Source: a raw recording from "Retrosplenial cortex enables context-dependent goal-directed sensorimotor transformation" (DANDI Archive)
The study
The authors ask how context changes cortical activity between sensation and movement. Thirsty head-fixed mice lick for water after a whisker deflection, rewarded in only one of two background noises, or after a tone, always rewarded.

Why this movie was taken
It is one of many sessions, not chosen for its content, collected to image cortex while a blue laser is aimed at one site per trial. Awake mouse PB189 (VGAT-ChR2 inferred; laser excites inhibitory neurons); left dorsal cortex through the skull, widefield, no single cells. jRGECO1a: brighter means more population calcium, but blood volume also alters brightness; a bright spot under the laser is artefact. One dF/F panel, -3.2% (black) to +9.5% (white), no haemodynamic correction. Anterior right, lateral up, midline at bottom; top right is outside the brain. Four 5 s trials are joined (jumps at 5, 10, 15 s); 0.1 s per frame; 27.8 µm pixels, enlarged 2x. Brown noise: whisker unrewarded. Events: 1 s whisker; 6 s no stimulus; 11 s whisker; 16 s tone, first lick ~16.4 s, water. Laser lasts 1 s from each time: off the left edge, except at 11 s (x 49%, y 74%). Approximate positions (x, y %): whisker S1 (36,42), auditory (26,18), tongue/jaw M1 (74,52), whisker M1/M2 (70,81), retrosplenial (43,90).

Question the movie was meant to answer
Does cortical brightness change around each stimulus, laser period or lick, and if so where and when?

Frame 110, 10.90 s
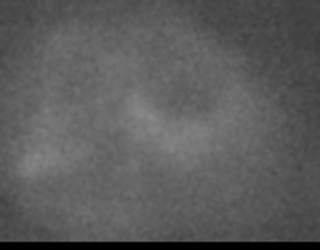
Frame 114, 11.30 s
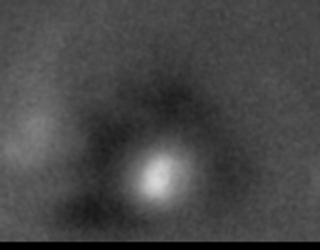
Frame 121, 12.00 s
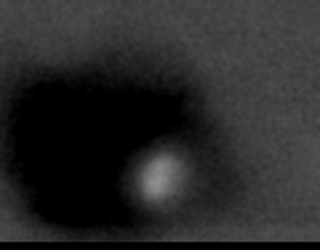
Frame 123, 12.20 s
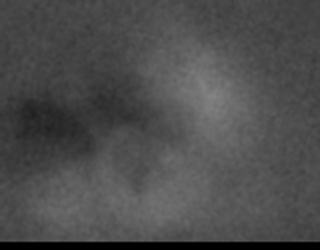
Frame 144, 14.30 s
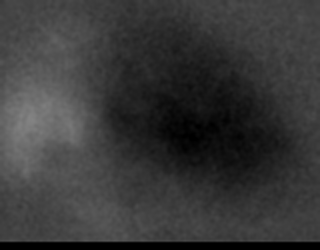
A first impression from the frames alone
The deepest quieting is displaced from the laser, one-sided and has abrupt borders. Frames: at 11.9 s the darkest zone lies lateral to the spot, near whisker S1 and face cortex. At 12.0 s it fills posterior and medial cortex but largely spares tongue/jaw M1, anterolateral cortex and the auditory region, with a fairly straight lateral border. Known: inhibition from activated GABA neurons should decline with distance. Inference: lost input along specific projections, or a triggered down state confined to a connected module, could set this shape. The artefact hides the centre, and this is one trial.

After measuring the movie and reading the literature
Quieting under a silencing laser is lopsided, unsteady
In one trial, a laser meant to switch on inhibitory cells at one spot in a mouse's cortex was followed within 0.2 s by quieting of a wide area, deepest about 1 mm to one side, but the shape kept changing, its edge was partly a display limit, and dips just as lopsided also occur with no laser.

The key test, averaging trials at this laser site, could not be run: the movies hold one such trial. The chance test that could be run went partly against the finding. Among 44 laser-free lows in the same mouse, 18% are as lopsided as this one.

A blue laser that should excite inhibitory neurons struck a medial cortical site for 1 s, together with an unrewarded whisker deflection. A wide area went quiet within 0.2 s. A patch on the tongue/jaw-whisker S1 border stayed low for 9 consecutive frames, against at most 2 elsewhere in the movie, and recovered within 0.1-0.2 s of the light ending; posterior cortex took longer.

The first reader was right that the low is off-centre. Its minimum lies about 1 mm lateral, in 24 of 24 combinations of baseline, window and excluded centre. It was not one-sided: all six sectors fell, and tongue/jaw M1 and anterolateral cortex lost about 2-2.6%. The border is less abrupt than it looks: in frame 121 about 20% of the picture is pinned at black, and the visible edge ramps over 0.6-0.8 mm. Nor is there one outline: posterior cortex was bright at 11.3 s, dark at 11.5, lighter at 11.6 and black at 12.0 s.

Display limits, the light artefact and single-trial excerpting could thus create the sharp edge, the hidden centre and part of the shape, but not the low itself: two tdTomato laser trials changed by only -0.35 and +0.28%.

Distance from the laser and each pixel's ordinary variability describe much of the map here (partial correlations 0.81 and 0.70), but the variability effect changes sign across six trials, and the late posterior excess is unexplained. Correlation with the laser site, a proxy for connections, failed as a predictor. Mechanism is untested, and a triggered or coincident down state remains possible. Off-centre lows appear in 5 of 6 other laser trials, but laser-free windows would give that in 14-59% of cases per site.

The source paper already reports widespread, site-dependent suppression and controls without it. The nearest work, PMC6892606, shows photoinhibition spreading over a millimetre with rebound. What is left is a single-trial map of a known kind.

A separate lead deserves averaging: in 5 of 5 no-lick control-beam trials in ChR2 mice, posterior cortex near the beam fell during the light, beyond all laser-free windows of its movie; 4 lick trials did not show it clearly, and one of two tdTomato trials dipped slightly.

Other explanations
(1) Lost input along specific projections, about 15%. FOR: the displaced minimum is robust and present from the first frame; the paper reports site-dependent downstream inhibition. AGAINST: laser-free correlation with the laser site does not predict depth (-0.04 early, -0.20 late in the no-laser movie; 0.35 and 0.06 here). That is only a proxy; no projection map was tested.
(2) A triggered or coincident down state of a posterior/S1 module, about 20% as main cause. FOR: posterior lows switch within 0.1-0.2 s apart from the lateral patch; frame 121 resembles control-beam lows (r 0.72 with main frame 64, 0.74 with other6 frame 114); wide lows occur without laser, and laser-free frame 200 has its minimum at (52,37) and r 0.65 with the early map. AGAINST: the lateral part lasts the whole laser period; the posterior comparison lows fell in control-beam time; laser-free frames 84 and 144 match the early map (0.71, 0.62) but not frame 121 (-0.01, -0.32), and 39, 29, 28 match poorly. Triggered and coincidental cannot be separated in one trial.
(3) Pure artefact, about 5%. Light hides the centre, clipping exaggerates the border, no blood correction. AGAINST: no comparable low in tdTomato nor, by its caption, in jRGECO1a-only controls; recovery in 0.1-0.2 s at the lateral patch is fast for blood.

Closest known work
Nearest: PMC6892606 (opened, passages). Photoinhibition in VGAT-ChR2 and other lines spreads 1 mm or more beyond the light through cortical coupling, with rebound; limits at boundaries between uncoupled areas are left for future work. Same: wide surround suppression, rebound. Differs: spike profiles by distance; no widefield map or displaced minimum in the passages read. Left as new: only a single-trial, off-centre, changing map.
PMC13313688 (opened, parts): same data; site-dependent suppression, averaged over trials.
PMC8795561 (opened, passages): anaesthetised VGAT-ChR2 fMRI; silencing forelimb S1 lowers blood volume in ipsilateral S1 (hindlimb, barrel), M1, S2, thalamus, striatum. Same: structured remote fall including barrel cortex. Differs: slow, 20 s light.
PMC8457825 (opened, passages): monkey V1, GtACR2; mixed off-target effects. Differs: species, opsin, scale.
PMC8324299 (opened, passages): PV-ChR2 inactivation and widefield imaging as separate experiments; no matching map seen.
PMC8285666 (not opened; abstract): reduced orofacial activity in a delayed whisker task; a possible contribution, as a whisker was deflected here.

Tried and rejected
Abrupt anatomical border: not supported; clipping and a 0.6-0.8 mm ramp account for much of it. Stable outline: rejected. Lopsidedness as special to the laser: not supported, 18% of laser-free lows match it. Displacement in other trials as a repeat: weak, chance 14-59% per site. Choice of baseline or exclusion radius as the cause of the displacement: rejected. Functional correlation with the laser site as predictor: failed. Variability alone: not enough, sign differs between trials. Control-beam lows as clean spontaneous lows: withdrawn. Averaging this laser site and a projection map: could not be run. Literature searches match titles and abstracts only and found no closer case.

